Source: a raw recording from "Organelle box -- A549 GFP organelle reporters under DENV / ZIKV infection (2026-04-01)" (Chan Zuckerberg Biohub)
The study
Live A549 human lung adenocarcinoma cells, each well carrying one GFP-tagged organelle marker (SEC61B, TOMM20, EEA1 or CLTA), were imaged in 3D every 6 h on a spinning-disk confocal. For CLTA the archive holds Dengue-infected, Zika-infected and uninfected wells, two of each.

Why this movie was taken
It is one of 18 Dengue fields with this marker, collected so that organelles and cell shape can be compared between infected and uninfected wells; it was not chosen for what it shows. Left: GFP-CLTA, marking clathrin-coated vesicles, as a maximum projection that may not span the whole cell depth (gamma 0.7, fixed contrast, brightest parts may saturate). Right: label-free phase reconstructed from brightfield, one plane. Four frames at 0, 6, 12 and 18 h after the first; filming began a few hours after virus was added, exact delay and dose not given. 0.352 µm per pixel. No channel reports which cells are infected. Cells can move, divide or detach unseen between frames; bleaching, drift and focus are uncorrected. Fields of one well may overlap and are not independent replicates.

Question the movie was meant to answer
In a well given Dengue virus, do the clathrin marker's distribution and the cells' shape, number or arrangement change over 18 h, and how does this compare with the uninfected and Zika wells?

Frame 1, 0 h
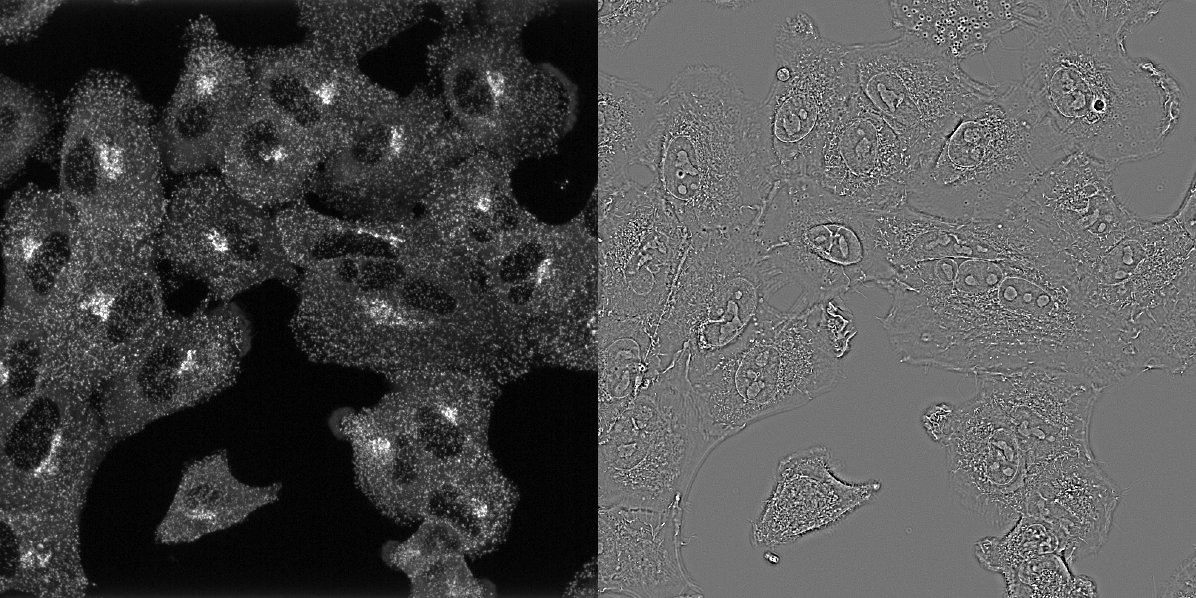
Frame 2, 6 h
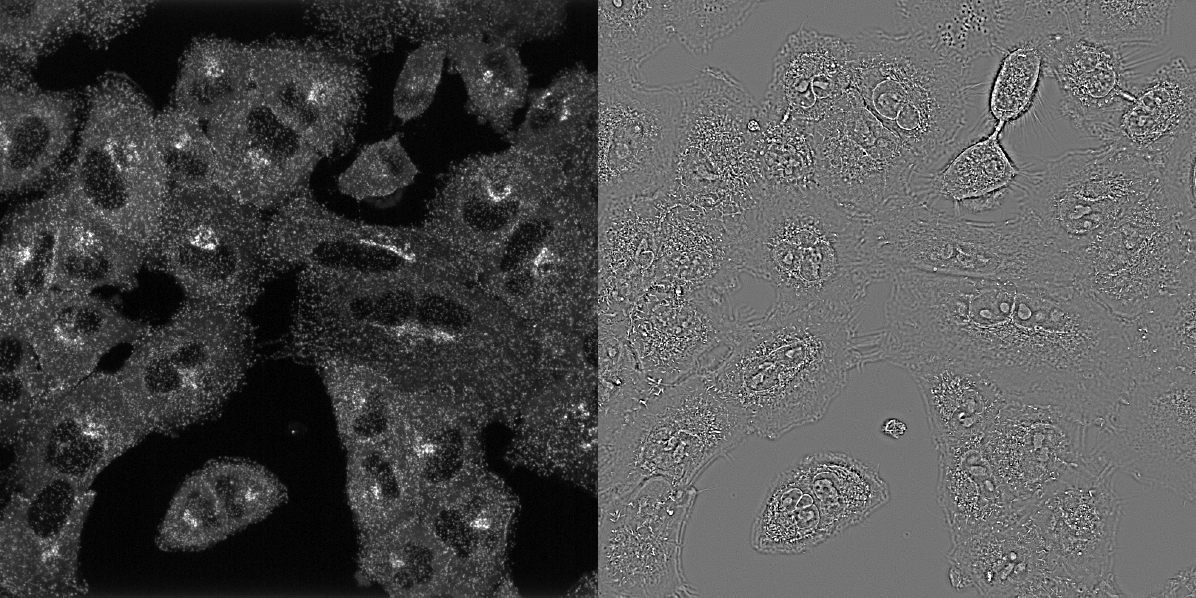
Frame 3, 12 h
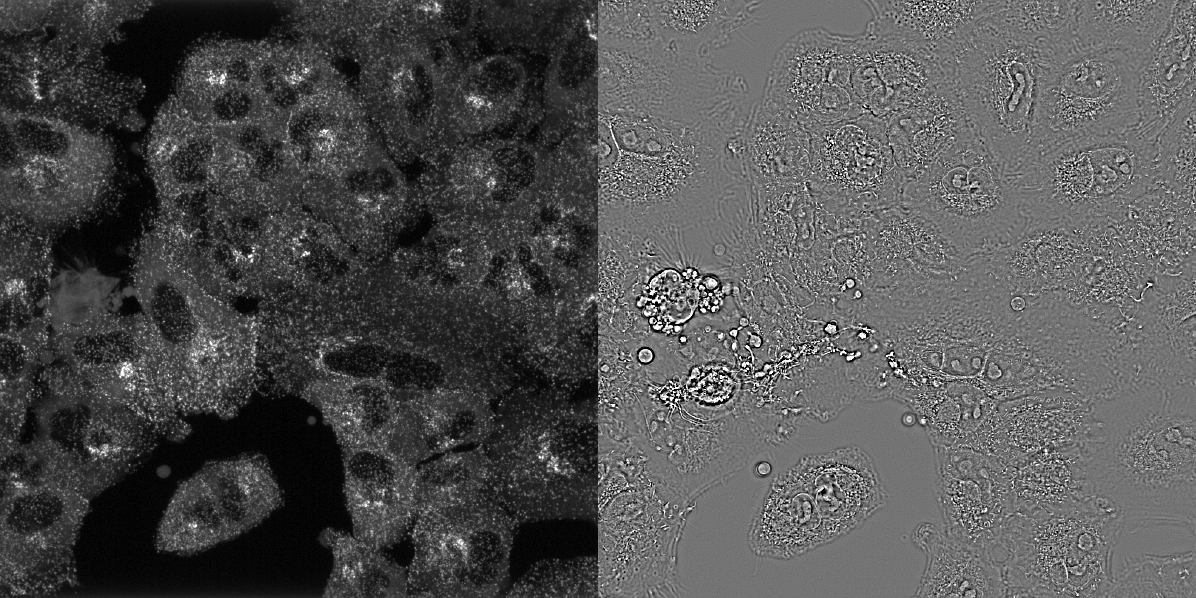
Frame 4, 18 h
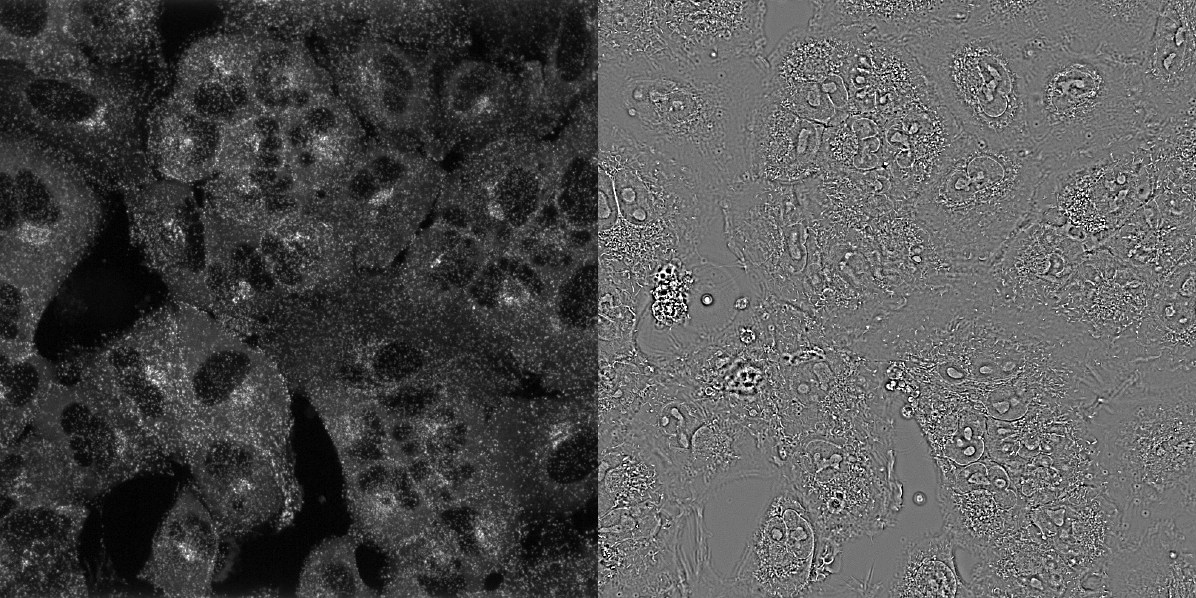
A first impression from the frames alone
Cells develop crowded, lobed CLTA-poor compartments, some curved around a clathrin-bearing centre. At 18 h several cells contain many small, closely packed CLTA-poor areas where most cells at 0 h had one or two smooth oval nuclei. Phase shows lobed or multiple nucleus-like outlines with nucleoli at many of these sites, some arranged around a granular zone. Inference: multilobed or multinucleated cells may arise from failed cytokinesis, mitotic slippage, fusion, or a perinuclear organelle or replication compartment indenting the nucleus. Some voids could instead be vacuoles or overlapping cells. The local grouping could suggest shared lineage or a local cause.

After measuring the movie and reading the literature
More lobed nuclei in dengue-well cells at 18 h
By eye, lobed or strongly curved nuclei were counted in 34 of 109 lung cells in three fields from dengue-treated wells after 18 hours, against 4 of 61 in two uninfected fields, but which cells were infected and what bends the nuclei were not tested.

The tests that would settle this could not be run: there is no label for infection, DNA or ER, mitoses fall between frames, and my automated counts did not show a consistent rise. What remains is a visible change and a hand count.

Many A549 cells in this dengue well end the recording with nuclei that are no longer smooth ovals. In the upper-middle and lower-right groups the nuclear space is divided into rounded, CLTA-poor lobes with envelope-like lines and nucleolus-like bodies in phase. In the clearest cell the outline is one continuous E shape whose hollow side holds a granular mass. A neighbour has lobes around a bright CLTA centre. At 0 h the same window held mainly smooth nuclei, one already indented; two-lobed forms appear by 6 h, earlier than the first reader stated.

On shuffled tiles I scored lobed or strongly curved nuclei in 34 of 109 cells in three Dengue fields at 18 h, from 1 of 70 at 0 h; in 4 of 61 cells in two uninfected fields, from 1 of 40; and in 9 of 38 cells in one Zika field, from 2 of 18. I had seen the frames before, so this was only partly blind, and cells within a field are not independent. Against it, automated void counts gave trends that changed with threshold and fell for Zika at two of three thresholds; void solidity did not separate conditions. Those detectors were not validated on the visible lobes.

The GFP projection can split one nuclear void or add voids from overlapping cells, and a single phase plane can make a folded nucleus look like several. Lobe numbers are therefore uncertain, but agreement between two channels argues against a pure projection effect. Crowding is weaker, since uninfected D1 covered as much of the frame, though local density was not measured. Multinucleation is possible in some cells.

My preferred reading, that a juxtanuclear compartment bends the nucleus during infection, is inference. The nearest paper opened shows Zika gathering ER into large perinuclear compartments (PMC10754076); others show ER aggregation around nuclei (PMC10766649) and one-sided clustering in A549 cells (PMC13288479). None reports lobed nuclei in the passages I read. A nucleus bent around a viral compartment is known from cytomegalovirus (PMC3447744, abstract). No paper accompanies these data, and one likely paper could not be opened. I class this as a new case of a known kind. The archive's SEC61B wells and virtual nuclear stain offer the next test: do lobed nuclei occur only where SEC61B condenses in the hollow?

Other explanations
1. Multinucleation by failed cytokinesis, slippage or fusion, about 0.12 as the main cause. For: some cells look two-nucleate, one with an extra small body at 0 h in the main field; 6 h gaps hide mitoses. Against: one continuous lobed outline (one cell). Not tested: DNA, lobe area.
2. Crowding or overlap, about 0.10. For: cell cover rises with time and lobed cells lie in packed groups. Against: uninfected D1 covers as much of the frame (0.92, against 0.88 in main and 0.91 in D4) with 2/32 lobed. Local density was not measured.
3. Well, handling or scorer effect without a viral cause, about 0.09. For: two control fields, one partly blind scorer. Against: four virus-treated fields in three wells agree by eye.
4. Stress or early death, about 0.07. For: blebbing cells in the main field at 12 h. Against: lobed cells stay spread and keep nucleolus-like bodies.
5. Vacuoles, projection or focus, about 0.02 as the main cause. GFP is a maximum projection: puncta above or below a nucleus, or overlapping cells, could break one void into several or add voids. Phase is one plane, and a section through a folded nucleus can make joined lobes look separate; focus differs between frames. This could have produced some GFP voids and affects the exact lobe count, but not the lobed outlines seen independently in phase.

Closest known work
Nearest opened: PMC10754076 (passages): Zika concentrates ER into perinuclear main replication compartments of 50-300 um2. Same: large juxtanuclear compartment. Differs: no nuclear lobing in the passages read; viral markers used. Left as new: only the time-dependent excess of lobed nuclei in Dengue fields, by eye.
PMC10766649 (opened, passages): ZIKV aggregates ER (including SEC61B) around nuclei and rearranges cytoskeleton; depends on the nuclear membrane protein SUN2; DENV2 replication also tested. No nuclear-shape result in the passages read.
PMC13288479 (opened, one passage; abstract): WNV and ZIKV replication vesicles cluster on one side of the nucleus in A549 cells, with aggresomes. No dengue and no nuclear lobing in the passage read.
PMC12968617 (opened, a methods passage only; abstract): vimentin cage in DENV and ZIKV infection; my nuclear-shape terms found no result.
PMC9640912, PMC5294983 and PMC7381349 (opened): DENV ER reporter, nucleus review and ZIKV organelles; no nuclear lobing in the passages returned.
PMC11647624 (abstract only): perinuclear vimentin at the concavity deforms cancer nuclei; no virus.
PMC3447744 (abstract only): kidney-shaped nucleus around the cytomegalovirus assembly compartment.
PMC5340982, recalled as a Zika factory paper, could not be opened, so earlier reporting is not excluded.

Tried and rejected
Automated void segmentation: density and solidity did not separate conditions; masks caught cell borders. Lobe-size void detector: inconsistent time trends, falling for Zika at two thresholds and for the main movie at one; not validated against visible lobed nuclei, so not counted for or against. Not measured: lobe total area against normal nuclei, spatial clustering, local density. Not opened because of the five-movie limit: Zika D6, the second Zika D5 field, Dengue D4 three-frame field, second uninfected D2 field; a folder other7 present in the sandbox was left unread for that reason. No further test could be run: the call allowance is spent.

